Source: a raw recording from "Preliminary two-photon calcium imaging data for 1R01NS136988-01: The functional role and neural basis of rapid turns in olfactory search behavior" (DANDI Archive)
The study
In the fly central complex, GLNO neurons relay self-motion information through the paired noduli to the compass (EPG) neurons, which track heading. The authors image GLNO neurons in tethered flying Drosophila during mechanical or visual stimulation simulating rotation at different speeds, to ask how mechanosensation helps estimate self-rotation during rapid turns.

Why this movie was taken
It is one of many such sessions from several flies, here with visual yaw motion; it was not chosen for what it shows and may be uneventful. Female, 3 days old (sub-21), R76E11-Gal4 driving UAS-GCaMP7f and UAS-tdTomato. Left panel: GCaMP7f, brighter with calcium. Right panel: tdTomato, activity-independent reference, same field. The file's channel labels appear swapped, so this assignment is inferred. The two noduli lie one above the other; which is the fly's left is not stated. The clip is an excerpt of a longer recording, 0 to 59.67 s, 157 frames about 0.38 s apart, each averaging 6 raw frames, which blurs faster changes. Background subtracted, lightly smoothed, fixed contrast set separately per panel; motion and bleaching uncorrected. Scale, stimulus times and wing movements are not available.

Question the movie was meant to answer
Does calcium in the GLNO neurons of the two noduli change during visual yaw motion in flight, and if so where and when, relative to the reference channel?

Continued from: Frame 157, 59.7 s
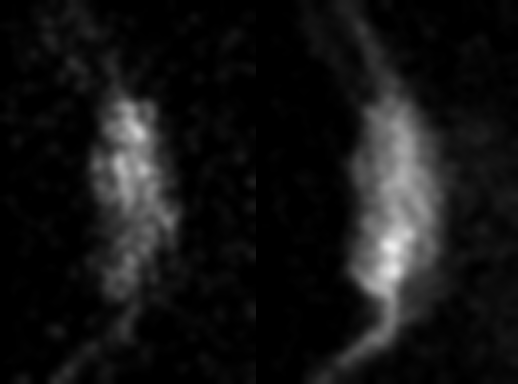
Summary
GLNO neurons carry self-rotation signals into the paired noduli. Connectome work shows that they contact PEN neurons there [PMC9477501], which can shift the EPG heading bump [PMC5440168]. An imbalance between noduli should therefore signal turn direction. In this fly, GCaMP7f in the two noduli traded dominance throughout the minute. The lower nodulus led at 0 s, the upper by 4.6 s and the lower again by 5.7 s. Further upper-dominant episodes began near 6.9, 11.5, 17.6, 20.3, 26.4, 31.0, 34.4, 37.1, 43.2, 53.6 and 57.0 s. Most lasted one to two seconds; the longest ran from 43.2 to 47.4 s. Strong lower surges followed at, for example, 9.6, 23.3, 38.3, 49.0 and 54.7 s. Some switches passed through dim balance, while others overlapped. Lower activity also lapsed and recovered without upper recruitment, as at 16.4, 40.2 and 50.9 s. Opposite tuning of left and right neurons to rotation probably explains the alternation, but its trigger is unknown.

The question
Partly. GLNO calcium clearly changes in both noduli, three- to fourfold and usually in opposite directions (correlation about −0.8). The lower core dominates GCaMP7f at 0.0 and 23.3 s; it has collapsed and the upper terminals lead at 11.5, 43.6 and 59.7 s. tdTomato stays brightest in the lower core in all five of these frames. It varies by only about 6%, mostly in step with the GCaMP7f of the same nodulus, as bleed-through would; motion adds little, and neither explains the reversals. Exchanges often finish within one or two 0.38 s steps, near the limit set by averaging and GCaMP7f kinetics. The movie cannot show that visual yaw caused them, or which turn direction each nodulus prefers, because stimulus times, wing movements and left-right identity are missing. Of the other flies' yaw sessions, one (rec_16171169) follows a similar sequence at nearly the same recording time, but the rest do not, so a shared stimulus sequence is only a hint.

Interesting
1. Lower activity can lapse without upper recruitment (16.4, 40.2 and 50.9 s). Each side may have its own drive rather than a strict reciprocal switch. I am fairly confident of the lapses, but not of the cause. Test with yaw pauses and speed steps, then silence one side's inputs.

2. Lower peaks look stronger than upper ones, but tdTomato is brighter in the lower nodulus by about the same factor, one third, and both sides change by similar fractions. The two GLNO groups probably respond about equally, with labelling or focus setting the brightness. Confidence is moderate. The lower side led in about 60% of frames, which could reflect uneven stimulation or a turning bias. Compare responses to matched opposite rotations across flies.

3. Calcium in the lower axon bundle follows its terminals, with no delay at the neck and roughly 0.4–0.8 s farther out, so it outlasts them at 25.6, 37.5 and 43.6 s. A second recording from this fly shows a similar delay. tdTomato there does not follow the terminals, so focus is not the main cause. Slower axonal entry or clearance is likely, but the mechanism is a guess. Use fast imaging with voltage and calcium sensors, and block axonal calcium channels or pumps.

